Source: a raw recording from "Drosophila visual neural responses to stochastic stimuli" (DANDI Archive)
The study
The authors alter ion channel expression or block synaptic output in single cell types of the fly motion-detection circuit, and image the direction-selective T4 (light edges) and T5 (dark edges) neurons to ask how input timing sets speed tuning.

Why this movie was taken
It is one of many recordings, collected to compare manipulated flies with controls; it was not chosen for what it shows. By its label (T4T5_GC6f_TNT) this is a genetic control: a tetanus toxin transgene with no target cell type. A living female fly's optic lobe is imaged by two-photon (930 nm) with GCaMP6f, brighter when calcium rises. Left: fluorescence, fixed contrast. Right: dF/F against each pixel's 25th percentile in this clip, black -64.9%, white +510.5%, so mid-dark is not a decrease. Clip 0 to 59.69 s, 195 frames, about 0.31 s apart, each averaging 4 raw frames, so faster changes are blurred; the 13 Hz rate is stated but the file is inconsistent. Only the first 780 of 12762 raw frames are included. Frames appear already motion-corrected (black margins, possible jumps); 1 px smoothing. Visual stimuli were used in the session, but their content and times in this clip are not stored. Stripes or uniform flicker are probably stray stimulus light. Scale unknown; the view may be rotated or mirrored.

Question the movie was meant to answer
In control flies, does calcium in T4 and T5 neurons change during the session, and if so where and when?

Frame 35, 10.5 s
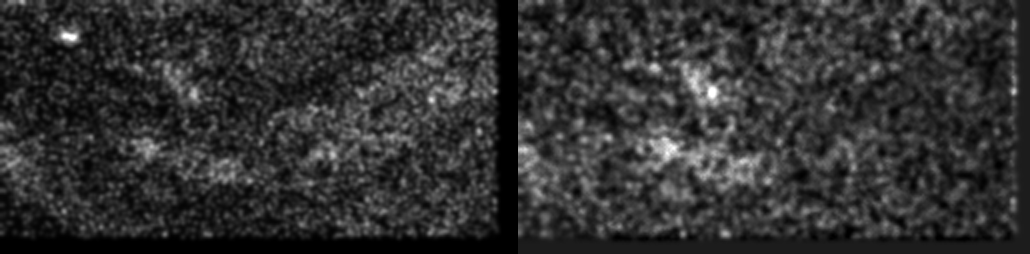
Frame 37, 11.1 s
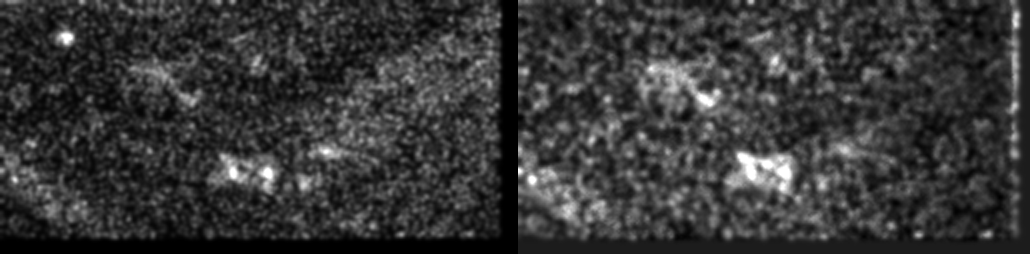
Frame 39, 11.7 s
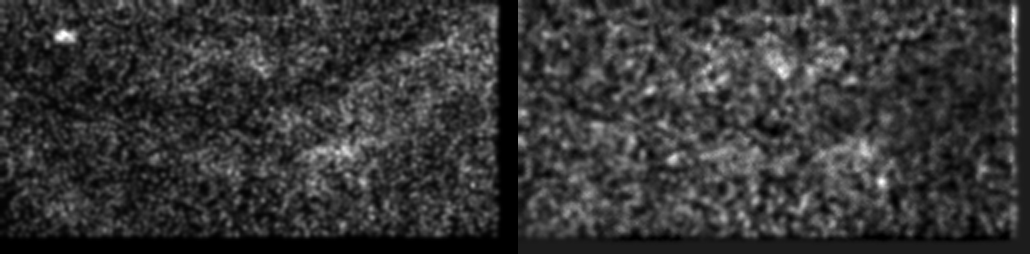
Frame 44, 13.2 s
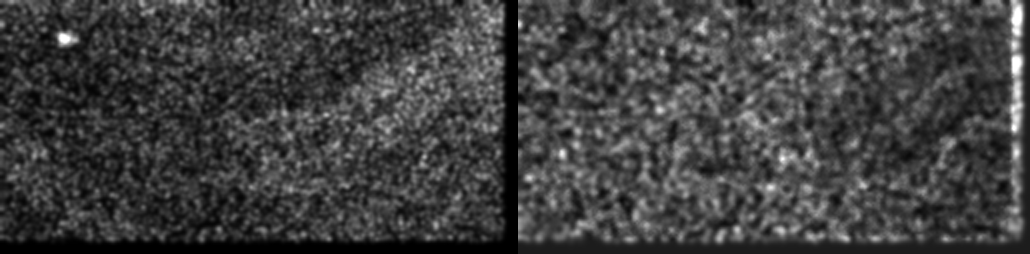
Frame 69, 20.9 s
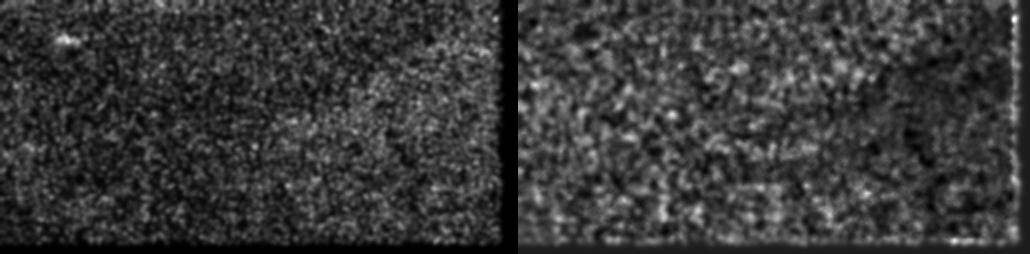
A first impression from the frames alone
The same ordered sweep recurs on the first and third brightenings but is nearly absent on the second. Seen: activity runs from the far end of the band to two foci next to the neuropil at 10.2 to 11.1 s and again at 58.8 to 59.7 s, with the same two foci brightest. On the second brightening (33 to 37 s) the band is weak and early, and the cluster nearer the compact structure dominates. Established: each T4 subtype prefers one direction. Inference: an alternating or changing stimulus direction, orientation or position would produce a strong, weak, strong sequence; change in depth or behavioural state could too. A plain repeated stimulus with simple fatigue does not predict recovery on the third cycle.

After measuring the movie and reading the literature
Motion detectors may be answering alternating sweeps
In one fly, a strip of motion-detecting nerve cells lit up strongly on two of three brightenings and weakly on the middle one, most simply because light edges swept back and forth and these cells prefer one direction, although the stimulus record that would prove it is missing.

The test that would settle this cannot be run: the stimulus log is not stored and the clip holds three brightenings of one fly, the third truncated. The test available in the main fly, a reversed order in the middle cycle, came out negative (rho 0.16, n=14).

What is seen is a real strong-weak-strong response. After removing stray light, the band beyond the neuropil's tapering end peaks at z 18.8, 4.1 and 15.8, with the same two foci brightest on the first and third. In equal 3 s windows the near-band areas are 56.8, 29.4 and 96.2, so the middle response is weak, not absent. Control patches and quiet periods show nothing comparable, and position and a reference spot are steady. Far-to-near order is visible on the first and third, with rho 0.71, but that agreement does not beat a null that keeps neighbouring tiles together (p 0.11-0.32). The compact cluster dominates the middle response, yet in equal windows it declines across all three (63, 42, 30).

One thing was missed. The band also sweeps at the first darkening and not at the second. The change therefore covers a whole light-dark cycle, as expected if each cycle is a light edge and then a dark edge moving one way.

Other flies support alternating direction, in part. Beyond the stricter null, order reverses between brightenings 1 and 2 in 2 of 5 (other4 rho -0.78, other2 -0.80), has the same sign without significance in 1 of 5, and does not reverse in 2 of 5; only 1 of 5 also returns to the first order on the third. In that fly, with slowpoke RNAi in Tm3, the front runs up, down and up the image, and its timing gradients flip sign for light and dark alike.

The inference is that edges alternated direction and that the band's cells prefer the first. That the main fly saw the same sequence, and that its weak response is null-direction suppression, are untested. A change of edge orientation or position, or of behavioural state, remains possible.

If the inference is right, it is ordinary. T4 and T5 cells are suppressed by motion opposite to their preferred direction (PMC5582866), are arranged retinotopically (PMC8769539), and are commonly located with edges in several directions. Nothing of principle is left as new. The source paper could not be opened, so whether it used or plotted such a series is unknown. Averaging four raw frames coarsens the order of a one-second sweep but would not create the amplitude difference.

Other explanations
1. A changed orientation or screen position in cycle 2, not an opposite direction: about 15%. For: no reversed order in the main fly. Against: near mirror-image gradients in other4; reversal in other2.
2. Behavioural state or gain lowers cycle 2: about 10%. For: no behaviour record; in equal windows the cluster also falls (63 to 42). Against: its peak z falls only from 11.2 to 8.9 while the near band falls from 16.8 to 4.1; gain cannot reverse order in other4 and other2.
3. Depth or lateral drift: about 3%. Against: steady reference spot and pattern, shifts at most 0.3 px. Slow axial drift over the minute could contribute to the cluster's decline, as the spot is 7% lower in 3.
4. Stray light, noise, display scaling: about 1%. Against: subtraction, control patches, similar light amplitude in cycles 1 and 2.
5. Fatigue alone: about 1%; recovery of the band in 3 (96.2 against 56.8 in equal windows) speaks against it, though it could add to the cluster's decline.

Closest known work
Nearest: PMC8769539 (opened, passages): GCaMP6f in T4/T5 terminals, bright and dark edges at 20 deg/s in four or eight directions, direction- and contrast-selective responses, retinotopic organisation. Same: cells, indicator, edge-driven directional responses. Differs: known stimulus, repeats averaged.
PMC13211874 (opened, passages): T4/T5 recordings began with ON and OFF edges in four directions for ROI selection. Same: the inferred kind of protocol. Differs: another laboratory, C2/C3 focus.
PMC5582866 (opened, passages): every T4/T5 subtype has preferred-direction enhancement and null-direction suppression; selectivity about 0.8 for ON and OFF edges. Same: would give strong-weak-strong. Differs: hand-drawn ROIs, averages.
PMC5047565 (abstract only): topographic map of directions in T4/T5 terminals.
Left as new: nothing of principle; only an unaveraged example in one control fly.

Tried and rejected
Tests that went against or did not help: reversed order within the main fly's cycle 2, not found (rho 0.16, n=14); 1-3 order in the main fly against a spatial-shift null, p 0.11-0.32; reversal in other3 and other6, not found; reversal in other5, p 0.30 under that null (0.017 by simple permutation, which treats neighbouring tiles as independent); darkening reversal in other2 and other4, p 0.04-0.16 depending on threshold; darkening reversal in other6, p 0.22-0.53. Main fly's brightening-1/darkening-1 order match 0.84-0.85: p 0.037 at one threshold, 0.30 at another. Response-map correlations as an A-B-A test: 1-3 above 1-2 in main, other3, other4, not in other2, other5, other6. Light time-course as a read-out of edge direction: not decisive. The cluster as a 'spared' control: weakened by equal windows.
Projection, averaging and excerpting: single plane, no projection. Averaging 4 raw frames (0.31 s) blurs a sweep that takes about 1 s, so order is coarse, but cannot create a threefold peak difference. Contrast is fixed within the clip. Excerpting truncates response 3 and leaves only three cycles; chance alternation cannot be tested. Frame-shift splices occur in other4 (frames 36, 37, 116), but the opposite directions are seen in unspliced frames 112-115 and 192-195.

